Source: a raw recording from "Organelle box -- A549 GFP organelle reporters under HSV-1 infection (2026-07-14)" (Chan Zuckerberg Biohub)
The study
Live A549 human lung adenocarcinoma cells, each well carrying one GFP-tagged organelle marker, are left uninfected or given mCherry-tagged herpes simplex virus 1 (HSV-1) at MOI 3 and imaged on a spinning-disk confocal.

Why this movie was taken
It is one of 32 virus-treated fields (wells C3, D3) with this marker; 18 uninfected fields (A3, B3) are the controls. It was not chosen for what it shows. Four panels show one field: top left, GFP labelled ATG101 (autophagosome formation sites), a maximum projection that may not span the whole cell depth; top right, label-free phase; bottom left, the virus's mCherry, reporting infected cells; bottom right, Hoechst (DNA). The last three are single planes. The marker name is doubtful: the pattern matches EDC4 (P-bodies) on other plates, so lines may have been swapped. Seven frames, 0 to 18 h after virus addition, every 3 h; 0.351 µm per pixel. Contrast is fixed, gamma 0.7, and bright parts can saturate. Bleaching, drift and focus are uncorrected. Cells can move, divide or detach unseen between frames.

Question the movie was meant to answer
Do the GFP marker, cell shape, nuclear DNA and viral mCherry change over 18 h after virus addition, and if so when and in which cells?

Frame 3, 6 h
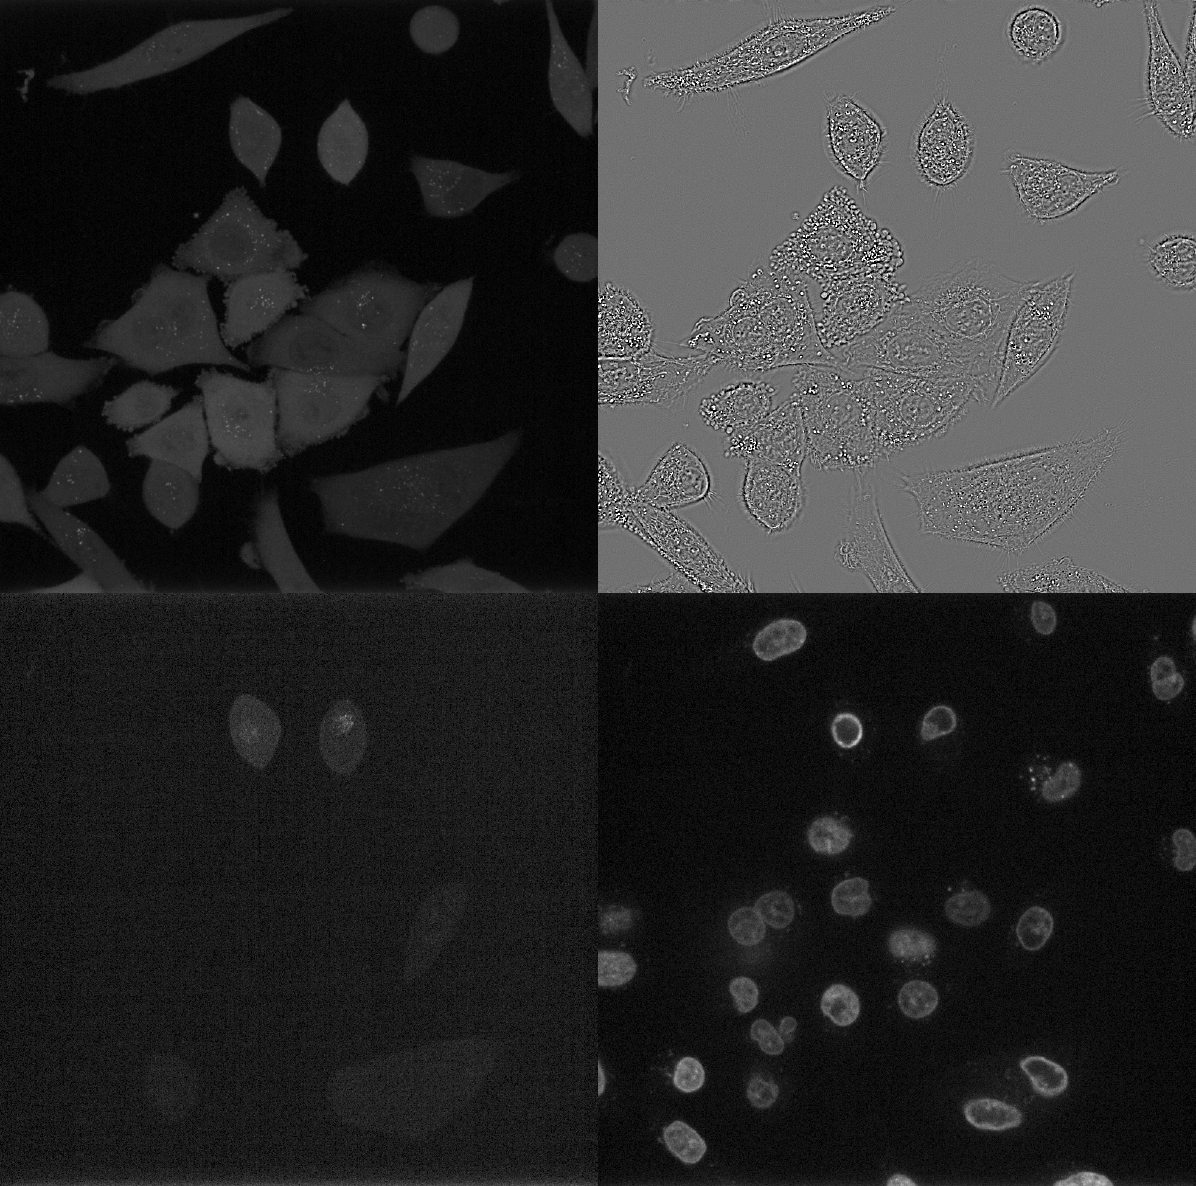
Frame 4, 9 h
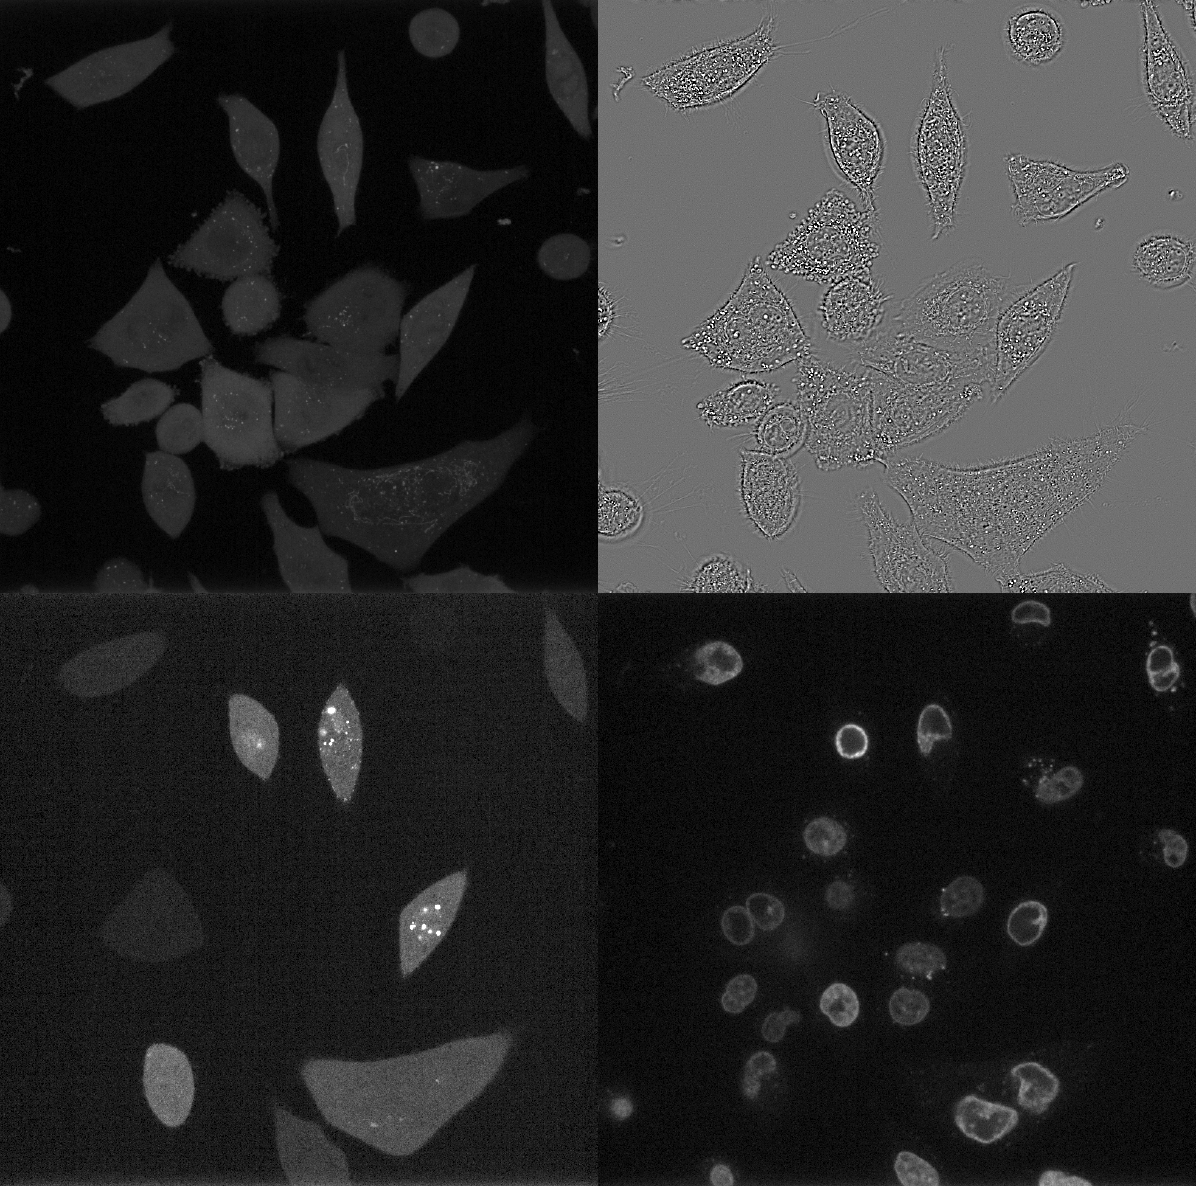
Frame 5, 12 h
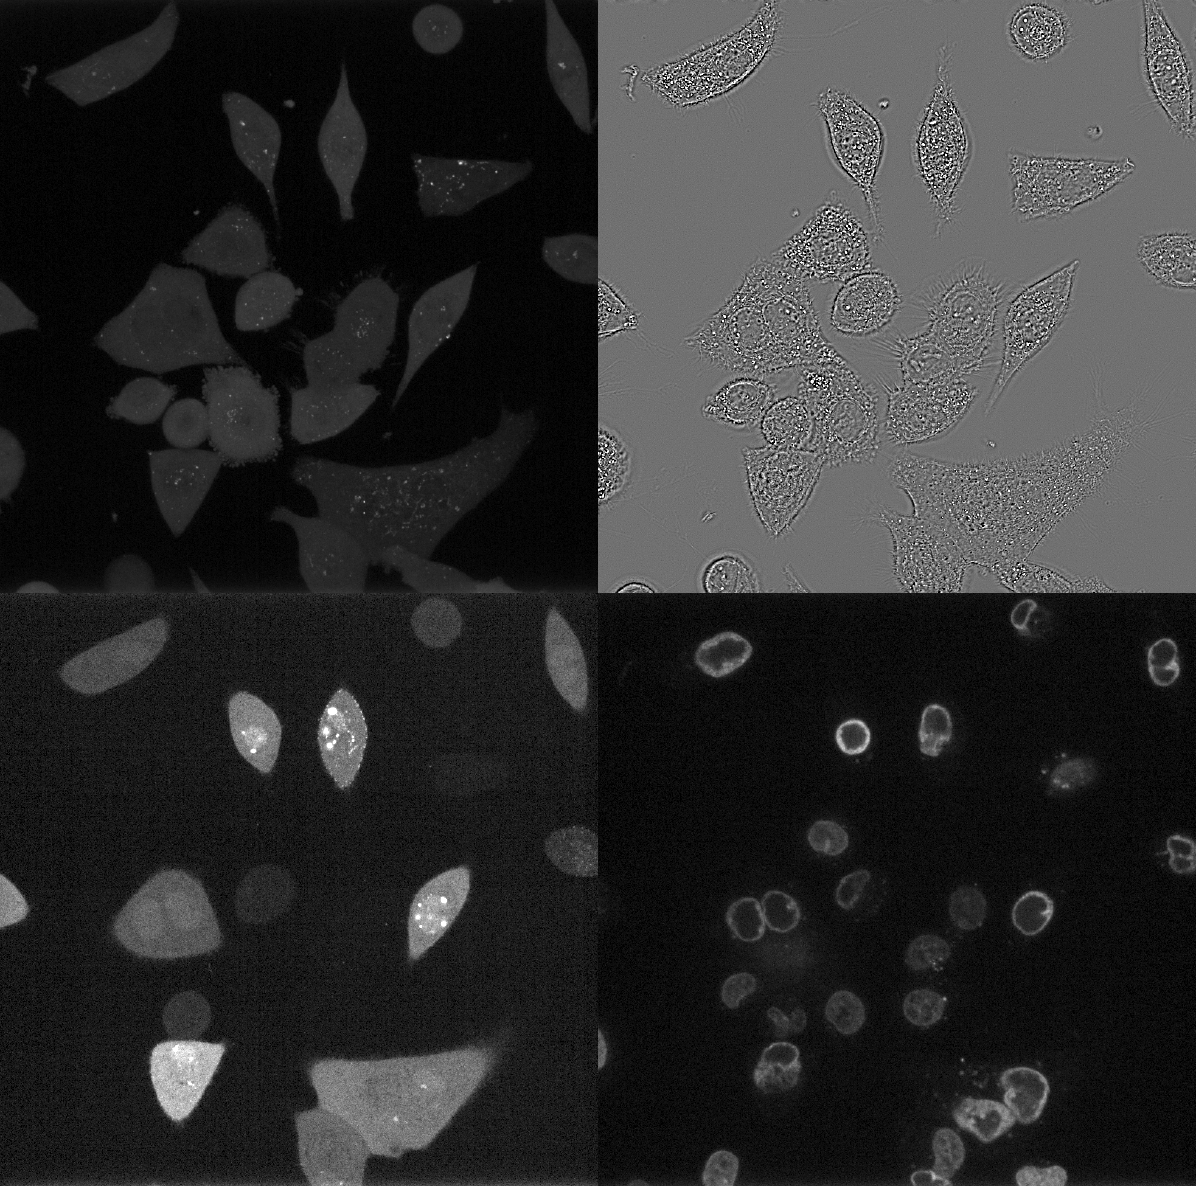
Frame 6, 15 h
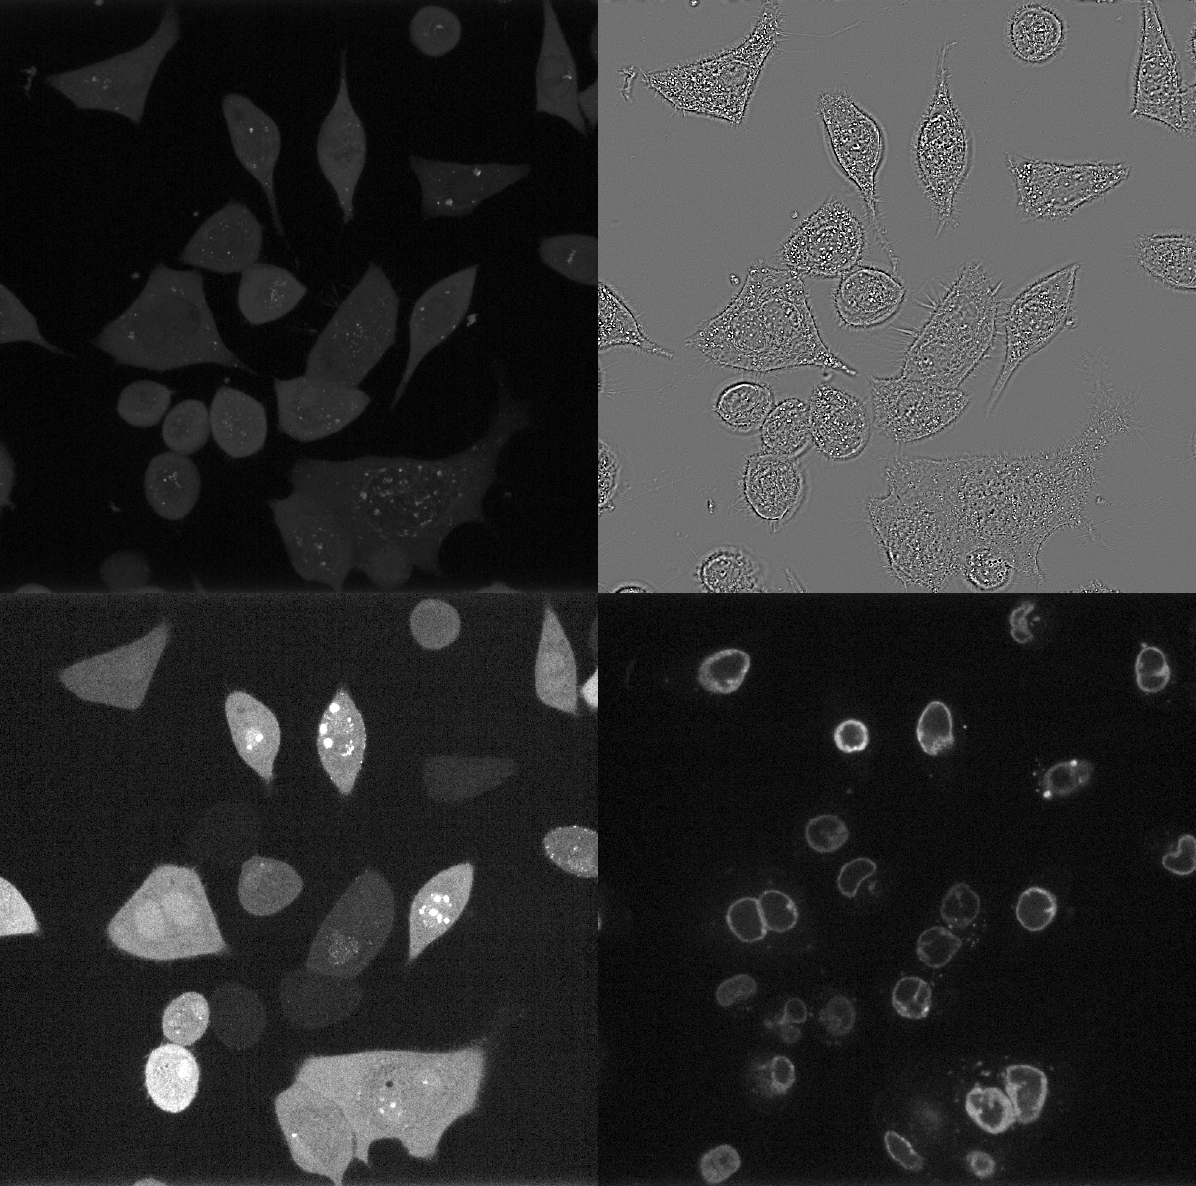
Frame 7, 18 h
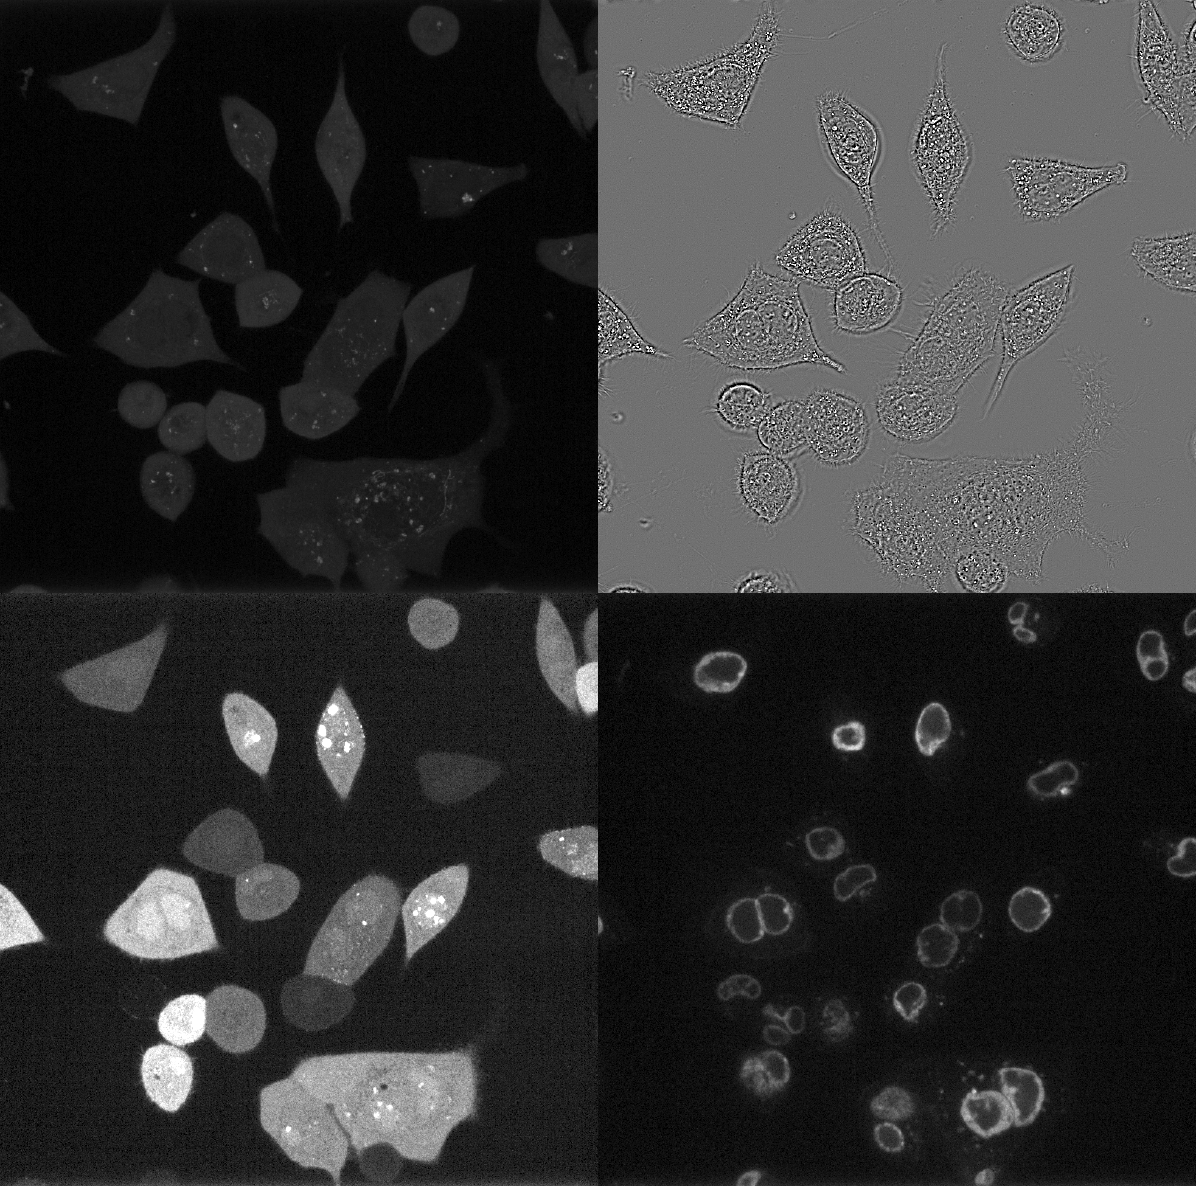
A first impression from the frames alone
Two cluster cells probably fuse, and virus specks appear over only one of the two nuclei before spreading. Seen: two separate outlines at 9 h draw together by 12 h and form one smooth elongated body with two nuclei at 15 h. Its diffuse mCherry is even from end to end and steps sharply at the touching neighbour. At 15 h fine specks lie over one nuclear region only; by 18 h diffuse signal has more than tripled and specks are spread through the body. Known: wild-type HSV-1 rarely forms syncytia, which usually needs syncytial mutations in gB, gK, UL20 or UL24, or a permissive cell type. Inference: cytoplasm was shared while the nuclei were at different assembly stages, so fusion may have carried virus into a less advanced cell. Tight overlap of two cells with similar expression remains possible.

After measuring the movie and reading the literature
Lung cells merge during herpes infection
In four filmed fields of herpes-infected lung cancer cells, five groups of neighbouring cells appeared to merge into cells with several nuclei, and in some of them one nucleus showed signs of infection before another.

What could not be tested comes first: no z-stack or membrane label, no infected control with fusion blocked, no strain name, and five of the other movies at most. The cause of fusion and any transfer of virus are therefore inference.

Two A549 cells at the right of the cluster are separate until 9 h, bilobed together at 12 h, and one smooth body with two nuclei at 15-18 h. Viral mCherry matches within 3% at both ends (79/76, then 247/239) while the neighbour is 2.5 to 3 times dimmer. Of 29 measurements on touching unfused pairs, median ratio 2.7, one was below 1.1, so matching alone would not be proof.

Likely fusion occurred in four of four infected fields, five events, and in neither of two uninfected fields checked by eye. That comparison is too small to exclude chance. Two of five events show unequal labels evening out: in D3_6 a very bright mCherry cell becomes a threefold larger, dimmer body holding about three quarters of the signal, and in D3_13 GFP of 191 and 95 becomes 136 and 124. The other three rest on lost boundaries and matched levels.

The nuclear asymmetry is seen: at 15 h ten of eleven specks lie over the lower nucleus, none over the upper; by 18 h the nuclei are similar. One other event of five shows it: in D3_6 the two original nuclei carry foci and cleared chromatin before the newcomers. At the next frame nuclear mCherry exceeds cytoplasm in all five, although one newcomer still looks uncleared. D3_13 shows uneven clearing but equal nuclear mCherry; the C3_4 event shows no clear lag; the other D3_6 event could not be scored.

One measurement speaks against tying the lag to fusion. A cell binucleate from the start also cleared one nucleus before the other at 9 h (1.25 vs 0.54). Nuclei may simply keep their own time. In the main pair both nuclei were cleared by 15 h, neither cell had clear mCherry at 12 h, and at MOI 3 both probably met virus early. The idea that fusion carried virus into a less advanced cell is not shown, and the specks became fewer more than they spread.

Could processing produce this? The GFP projection could hide an overlap, but mCherry and phase are single planes and show no boundary. The single mCherry plane could exaggerate speck asymmetry. Three-hour gaps hide the fusion itself. Contrast is fixed; some donor pixels in D3_6 are saturated.

HSV-1 syncytia are well known (PMC13556964). Left as new are filmed A549 examples and nuclei out of step. Next: count all fields, and use the archive's 3D GFP and phase stacks.

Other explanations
1. Tight overlap of unfused cells with similar expression, about 0.10 for this pair. For: one unfused touching pair in this field matches within 2%; GFP is a projection; event A has a brighter patch (329 vs 212 and 194) and a small GFP step at its right arm that could be overlap. Against: no line or step in three channels, match held over 3.1-fold rise; an unfused pair of fairly similar level keeps a line (D3_13); dilution in A and C.
2. Failed division or pre-existing binucleate, about 0.01: two cells followed from 0 h, no mitosis seen at the sampled frames.
3. Spontaneous fusion unrelated to virus, about 0.05-0.1. Against: 0 of 2 control fields. But 4 of 4 against 0 of 2 fields is too few to exclude chance (about 0.07 by exact test), and fields within a well are not independent. A very bright GFP cluster in B3_0 stayed bright (933 to saturated) beside neighbours at 95-139 for 18 h; at saturation a small loss would be missed.
4. Speck asymmetry is partly a focus effect (single mCherry plane), about 0.2. Against: both Hoechst outlines are in focus, and the diffuse nuclear level differs too.
5. Nuclei differ by their own timing, with or without fusion. Supported by the unfused binucleate cell and at least as likely as viral transfer at MOI 3.

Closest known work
Nearest: PMC13556964 (opened; review of syncytium-forming HSV-1). Same: infected cells fuse with neighbours into multinucleate cells; clinical isolates rarely do, mutants in gB, gD, gK, UL20 or UL24 do, and salubrinal makes wild-type virus do so. Differs: passages read give no nucleus-by-nucleus timing and no A549. Left as new: five filmed examples in A549, and nuclei out of step in some shared cytoplasms.
PMC8472851 (opened; gB/gK control of fusion): same mechanism; no live imaging in passages read.
PMC7948757 (opened; live reporter staging in fibroblasts): same staging variation between cells; no passage on syncytia found.
PMC3432071 (opened; tagged VP26 aggregates in nuclei): similar-looking spots; tag here unknown.
PMC9431706 (opened) and PMC3698045 (opened; HSV-1 in A549): nothing on fusion found.
PMC10892784, PMC1779275, PMC2186317 (not opened, abstracts only): fusion by hyperfusogenic strains or UL20 mutants.

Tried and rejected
GFP mixing in the main pair: uninformative. 12 h mCherry as donor test: within noise. Automatic nuclear segmentation: failed for many frames by its outlines (labelled 'small', merged nuclei, generous masks); only frames where the outline and the eye agree are used, and the main pair's 18 h values (1.48, 0.85) and pre-existing giant cell's (0.85 vs 1.09; 0.68 vs 1.40) are not relied on. C3_4 body at x 250, y 350 keeps an mCherry step and the D3_13 pair at x 540 a line, so both were rejected as fusions. B at frame 6: some cytoplasm points fell outside the body, not used. My earlier draft claimed the lag was shown in three bodies and implied it followed from fusion; the unfused binucleate cell made me narrow this. All ten searches and all five other movies were used.

